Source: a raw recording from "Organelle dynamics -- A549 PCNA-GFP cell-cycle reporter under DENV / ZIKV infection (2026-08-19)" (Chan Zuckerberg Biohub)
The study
Live A549 human lung adenocarcinoma cells, endogenously tagged with PCNA-GFP, were left uninfected (well B2) or exposed to dengue (B3) or Zika (B4) virus at MOI 5, with 70,000 cells seeded per well. They were imaged in 3D on the mantis label-free and light-sheet microscope. There is one well per condition and 25 fields per well; fields of one well can overlap, so they are not independent replicates.

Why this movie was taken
It is one dengue field from a collection pairing a cell-cycle reporter with label-free imaging during infection; it was not chosen for what it shows. Left panel: PCNA-GFP fluorescence (white), which reports DNA replication foci in S phase. Right panel: label-free phase, one plane, same field. No channel reports which cells are infected. 67 frames, 30 min apart, 5 to 38 h after infection; 0.227 µm per pixel. Fluorescence is a projection that may not span the cells' whole depth, reduced in size, at gamma 0.55 and fixed contrast; the brightest parts can saturate. No correction for bleaching, drift or focus.

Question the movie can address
How do PCNA signal, cell-cycle behaviour and cell appearance change, if at all, between 5 and 38 h after dengue exposure, and how does this compare with the uninfected and Zika wells?

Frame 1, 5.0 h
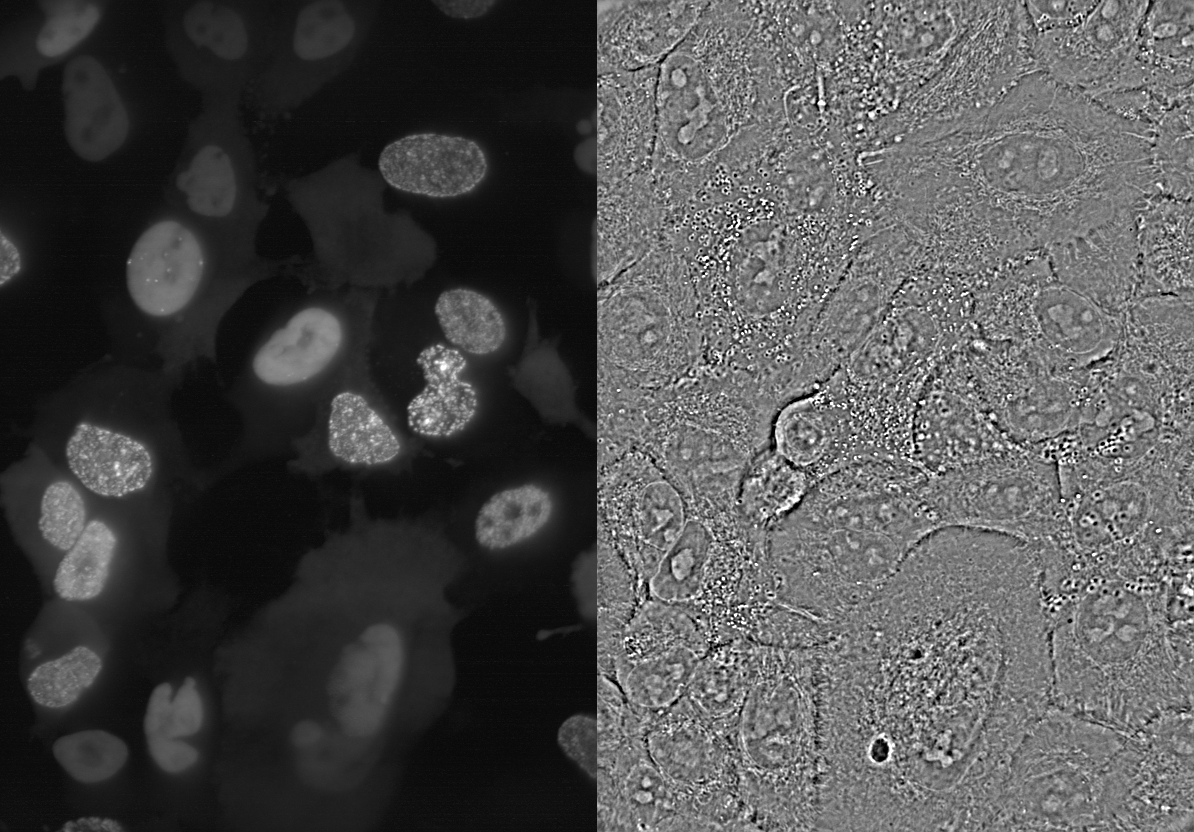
These are A549 lung carcinoma cells in a nearly confluent sheet, an epithelial line that dengue virus can infect. PCNA is the sliding clamp that holds DNA polymerases on the template. It is diffuse in the nucleus in G1 and G2 but gathers at replication sites in S phase: many fine foci early, and fewer, larger clusters late. Dengue copies its RNA on remodelled ER membranes in the cytoplasm, so any effect on the cell cycle would be indirect, through stress, innate signalling or viral proteins. The experiment asks whether replication, division or cell structure changes as infection proceeds.

At 5 h the population is unsynchronised and actively cycling. Several nuclei are packed with fine foci, while a lobed nucleus carries coarser, brighter clusters, probably mid to late S. One bright, smooth nucleus keeps only a few spots, consistent with finishing S and entering G2. Dim, even nuclei are probably in G1 or resting, although expression differs between cells and some nuclei seen in phase have almost no PCNA signal. Most cells are flat and spread, with clear nucleoli; two adjoining cells are rounded, either dividing or unhealthy. Nothing here identifies infected cells, and this early state serves as the baseline.

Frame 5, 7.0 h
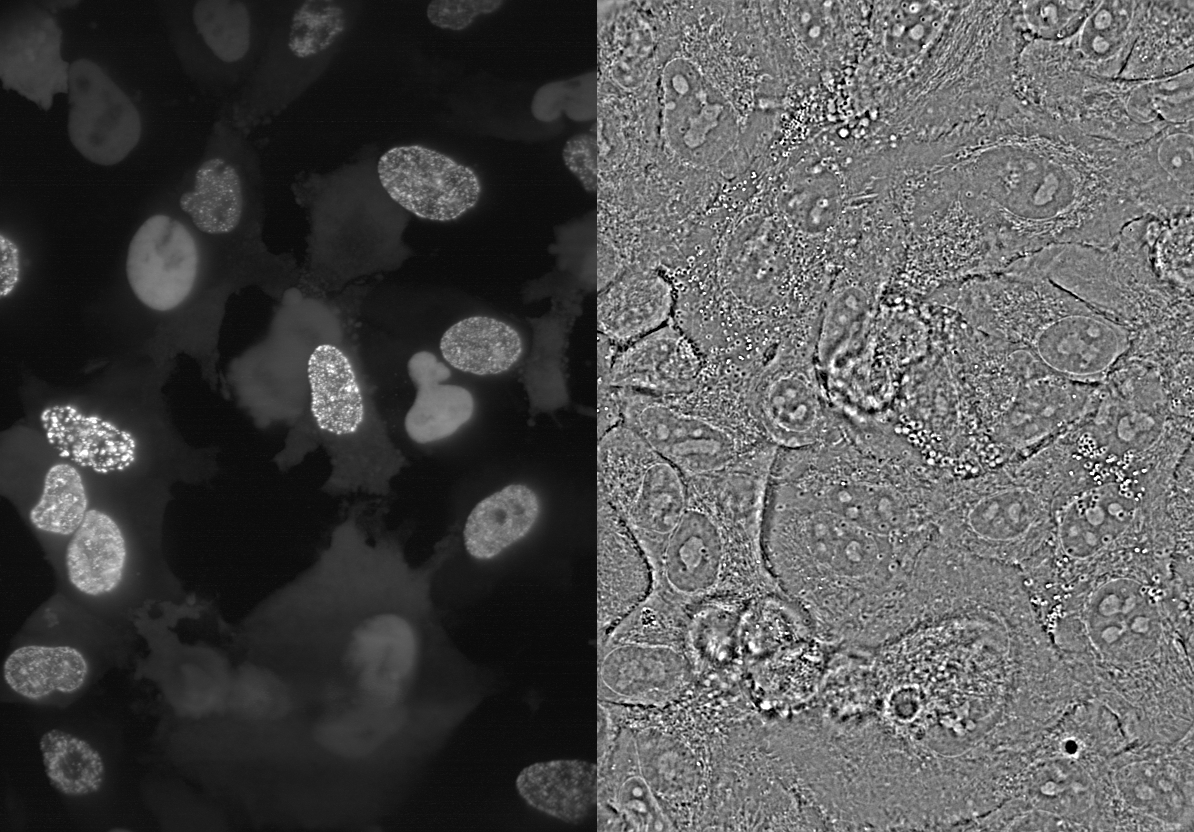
The cells keep moving through the cell cycle, with no sign of a block at 7 h. The lobed nucleus gathers PCNA into fewer, larger clusters until 6 h. By 6.5 h nearly all are gone, and by 7 h its signal is smooth: the clamp has been released as DNA synthesis ended, supporting the late-S reading. The bright oval nucleus likewise loses its last spots and enters G2. Three dim, even nuclei acquire foci, marking S-phase entry, while another S nucleus coarsens from fine foci into large clusters.

Two cells spread PCNA throughout the cell, one by 5.5 h and the other by 6.5 h, as happens when the nuclear envelope breaks down at mitotic entry. The first rounds, then becomes a cluster of blebbed bodies; the second becomes irregular and blebbed. Turbulent mitosis or death could explain both. A rounded cell with little PCNA signal is replaced by two adjoining cells at 7 h, probably daughters. None of this can be attributed to dengue.

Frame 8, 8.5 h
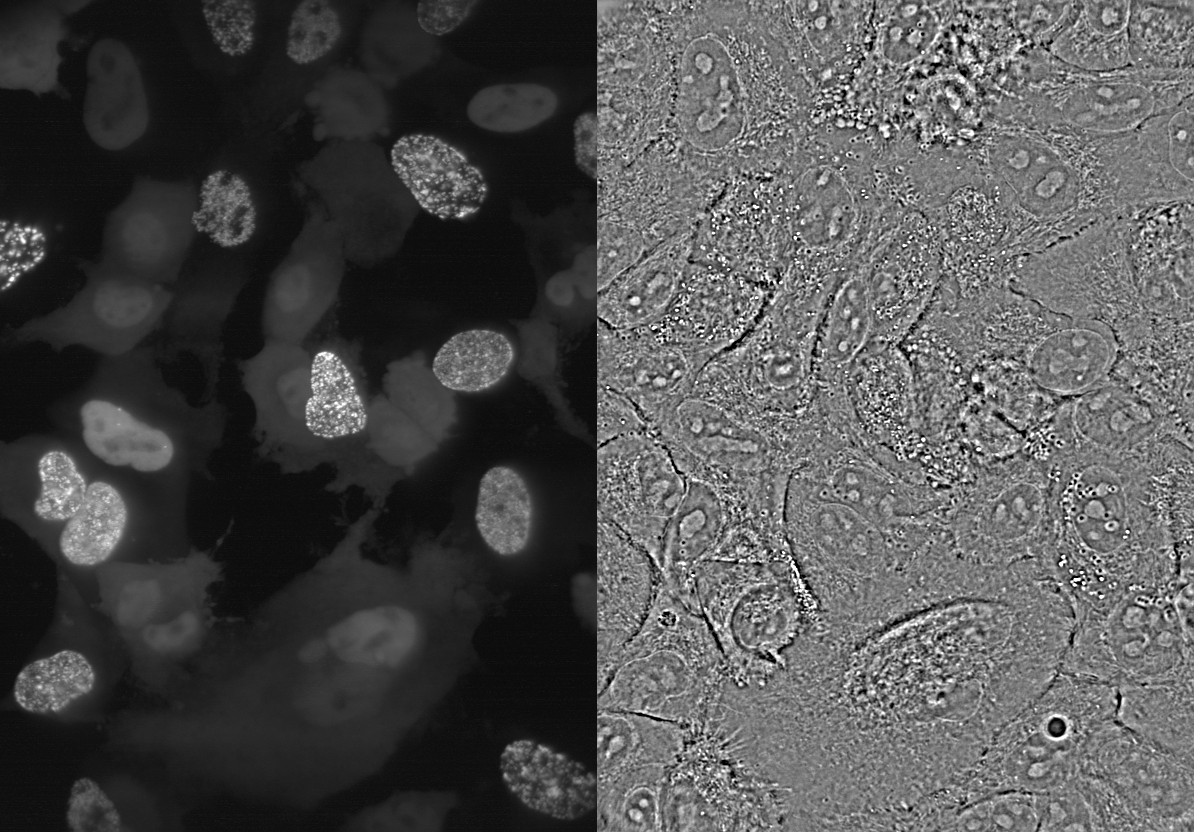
The cells carry replication through to division, completing normal-looking mitoses 8.5 h after dengue exposure. The oval G2 nucleus releases PCNA throughout its cell by 7.5 h as the envelope breaks down. Two round daughters are present at 8.0 h, and by 8.5 h they have flattened and are reimporting PCNA into new nuclei. The formerly lobed nucleus follows: its cell is round at 8.0 h, with a darker central band where condensed chromosomes probably exclude PCNA, then splits into two blebbing halves. A third cell near the top also rounds and appears to divide.

The two blebbed cells flagged earlier were not dying: each has spread again with two nuclei, so the blebbing was turbulent mitotic exit.

Replication continues alongside. One nucleus goes from large late-S clusters at 7.5 h to a few peripheral spots at 8.0 h, while others coarsen and a smooth one gains foci. Nothing yet indicates a viral block, though infection status remains unknown.

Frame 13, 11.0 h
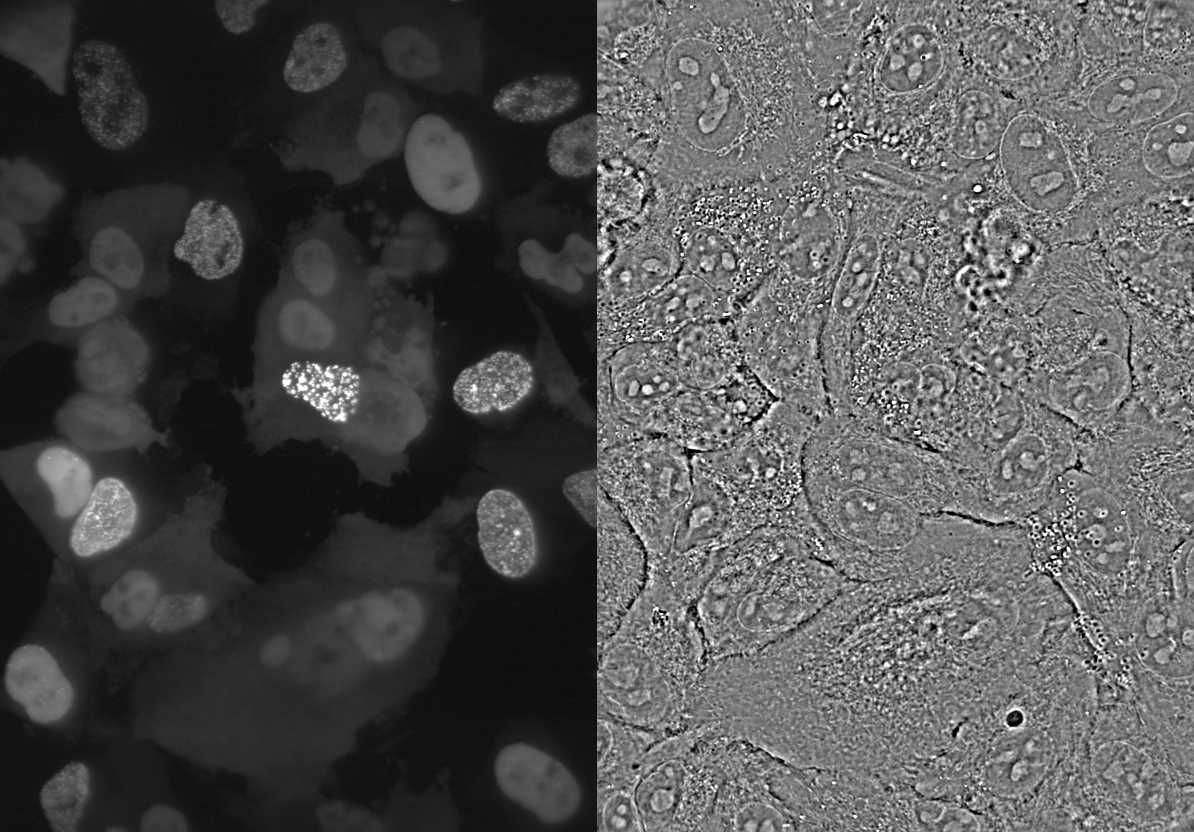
The cells are finishing S phase in a wave and still dividing at 11 h. Five nuclei release their clustered PCNA as synthesis ends. Foci coarsen gradually, but the last step is abrupt: the upper-right nucleus goes from large clusters at 9.5 h to smooth with a few spots at 10.0 h. The central nucleus is still coarsening. Two smooth nuclei near the top gain fine foci by 11.0 h, so S-phase entry continues too.

The smooth nucleus that still had a few spots at 8.5 h reaches mitosis by 10.0 h, with a round cell and a dark metaphase-like band. Two cells are present by 10.5 h and spreading by 11.0 h, so its G2 was short and no G2 block is evident.

One dim cell contracts into blebbed bodies by 10.0 h, and fragments persist around it. This is probably death, though earlier blebbing cells recovered. One half of the formerly lobed cell's division holds several patchy PCNA-positive bodies, possibly faulty nuclear reassembly. Neither can be tied to dengue.

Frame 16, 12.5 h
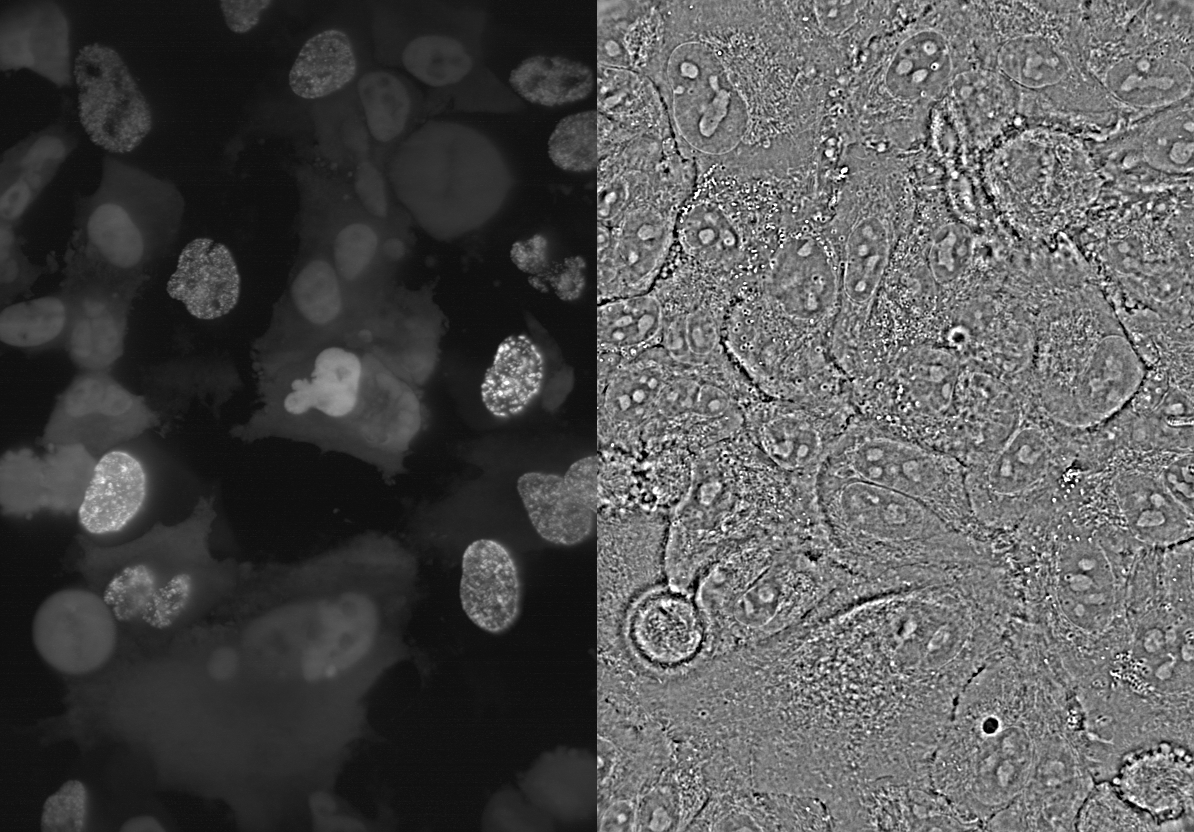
The cells that finished S phase earlier are now entering mitosis in a cluster, so these cells show no G2 block at 12.5 h. Four smooth G2 nuclei spread PCNA through rounding cells as their envelopes break down, two by 12.0 h and two between 12.0 and 12.5 h. The large upper cell has a faint dark midline, probably chromosomes aligned at metaphase. The left-edge cell goes from round to broad and blebbed within 30 min, suggesting mitotic exit.

The central nucleus completes replication abruptly: its dense clusters thin to a few at 12.0 h as nucleoplasmic PCNA rises, then vanish by 12.5 h, consistent with clamp unloading. Its right-hand neighbour coarsens toward late S, while the dim paired nuclei at lower left and the lobed nuclei at the right edge gain foci, so irregular nuclei can still start S phase.

The cell that contracted at 10.0 h does not spread again. Its blebs give way by 11.5 h to a slender, phase-bright body, and by 12.5 h to two compact pieces evenly filled with PCNA and without a distinct nucleus. Death leaving persistent remnants is therefore likelier than recovery from a turbulent division.

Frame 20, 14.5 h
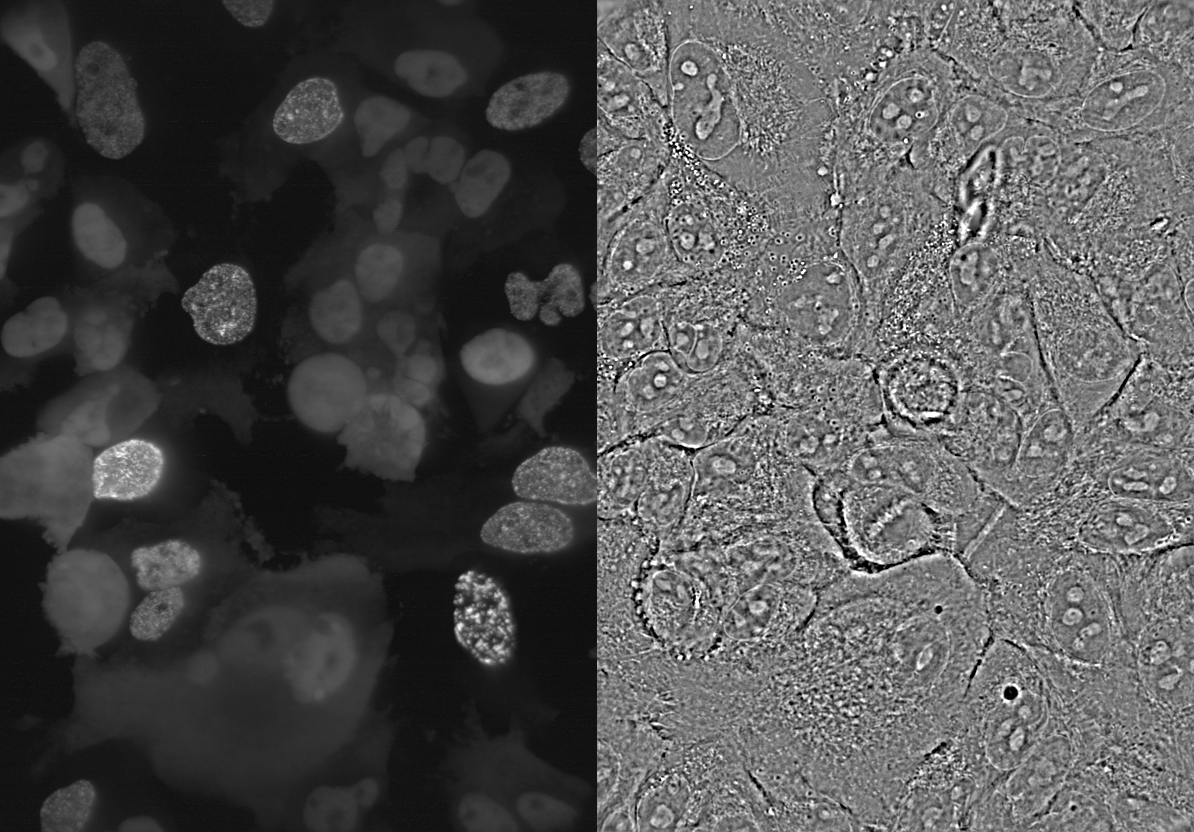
The cells still pass from replication into mitosis at 14.5 h, so these divisions show no G2 block. The bright, blebbed central nucleus, smooth since 12.5 h, stays intact to 13.5 h. By 14.0 h PCNA fills a rounded cell as the envelope breaks down, giving a G2 of roughly 1.5 h, and it remains round at 14.5 h. Its irregular shape did not stop mitotic entry.

Its right-hand neighbour ends S phase abruptly, from dense clusters to isolated bright spots at 13.0 h to smooth by 13.5 h. A lower-right nucleus coarsens from fine foci into large clusters, marking progress toward late S.

The large upper cell has exited mitosis: PCNA reappears in small nuclei, one group lobed. The lower-left round cell blebs from 13.0 h, then looks rounder at 14.5 h, so completed division is uncertain.

Phase reveals a sharp metaphase plate in a cell almost lacking PCNA signal, showing that the reporter misses some divisions. None of this identifies dengue-infected cells.

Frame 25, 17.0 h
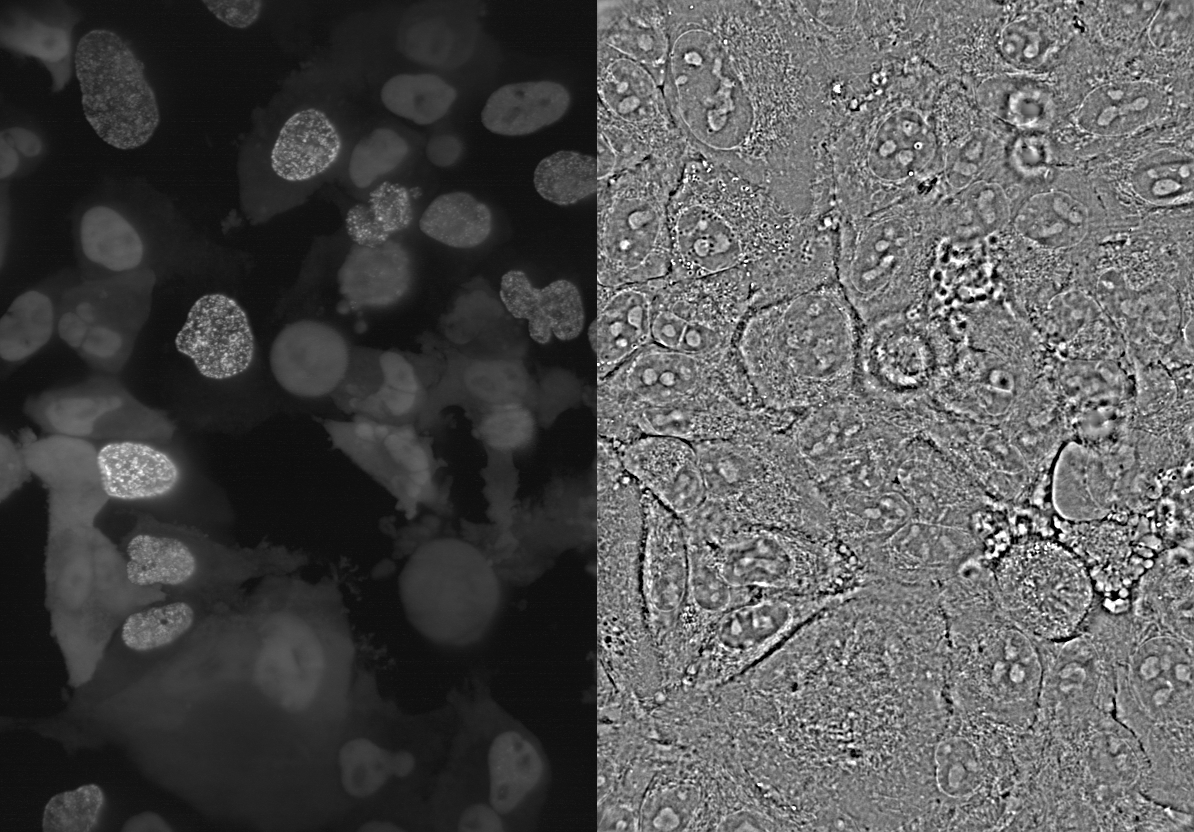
The cells still replicate and divide at 17 h, but one mitosis appears stalled. The central cell has stayed round with PCNA throughout it since 14.0 h, about 3 h. Its former right-hand neighbour, by contrast, goes from a nucleus at 14.5 h to a metaphase-like midline at 15.0 h and is spreading by 15.5 h. A spindle-checkpoint delay is plausible, but a dying rounded cell cannot be excluded.

The lower-right nucleus sheds its late-S clusters, leaving isolated spots at 15.0 h and almost none at 15.5 h. By 17.0 h its cell has rounded with PCNA released throughout, so G2 was again short, roughly 1–1.5 h. A lobed upper nucleus is mostly smooth until 16.5 h, then fills with foci by 17.0 h as S phase begins.

Just above the stalled cell, two smooth nuclei distort and give way to a contracted, blebbed body, vesicular in phase. Without preceding mitotic rounding, death is likelier here, though earlier blebbing cells recovered. Dengue's contribution to this or the stall is unknown.

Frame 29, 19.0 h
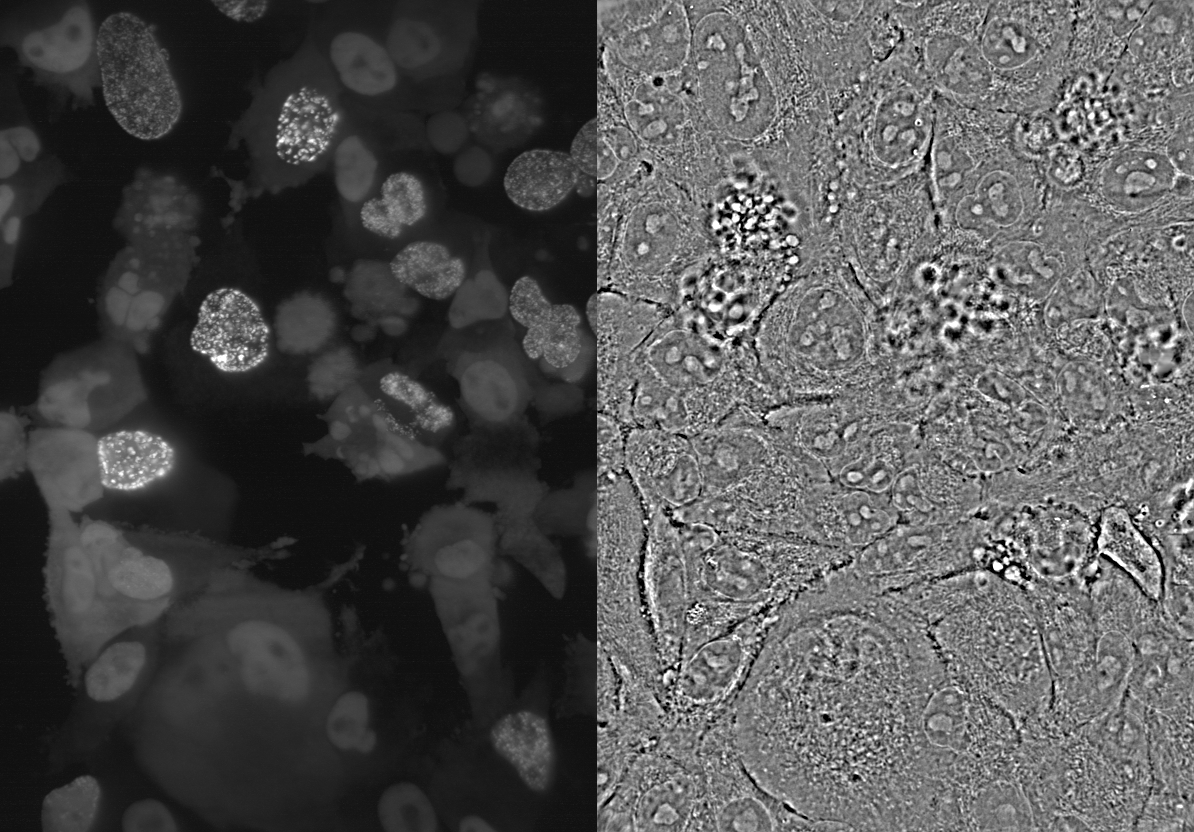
Several cells now appear to die directly from interphase while neighbours keep replicating. Two smooth-nucleus cells, one near the top right and one at upper left, look normal at 17.5 h. By 18.0 h their cytoplasm has contracted into beaded vesicles around still-distinct, shrunken nuclei, and by 18.5 h both are blebbed bodies. The cell beside the upper-left one collapses too. Without rounding or PCNA release first, this fits apoptosis better than turbulent mitosis. Similar timing could reflect infection, but crowding or phototoxicity could also explain it; the uninfected well is needed.

The stalled cell stays round until 18.0 h, about 4 h in all, then becomes two blebbed bodies by 18.5 h: delayed division or fragmentation. The lower-right mitotic cell instead finishes by 17.5 h and spreads with two nuclei.

S phase continues: the upper nucleus coarsens into late-S clusters, the lower-left pair goes smooth, and a lower-right nucleus gains foci. Near the stalled cell, a smooth nucleus gains foci abruptly at 18.5 h, with loose puncta alongside, possibly replicating micronuclei or sites of DNA repair.

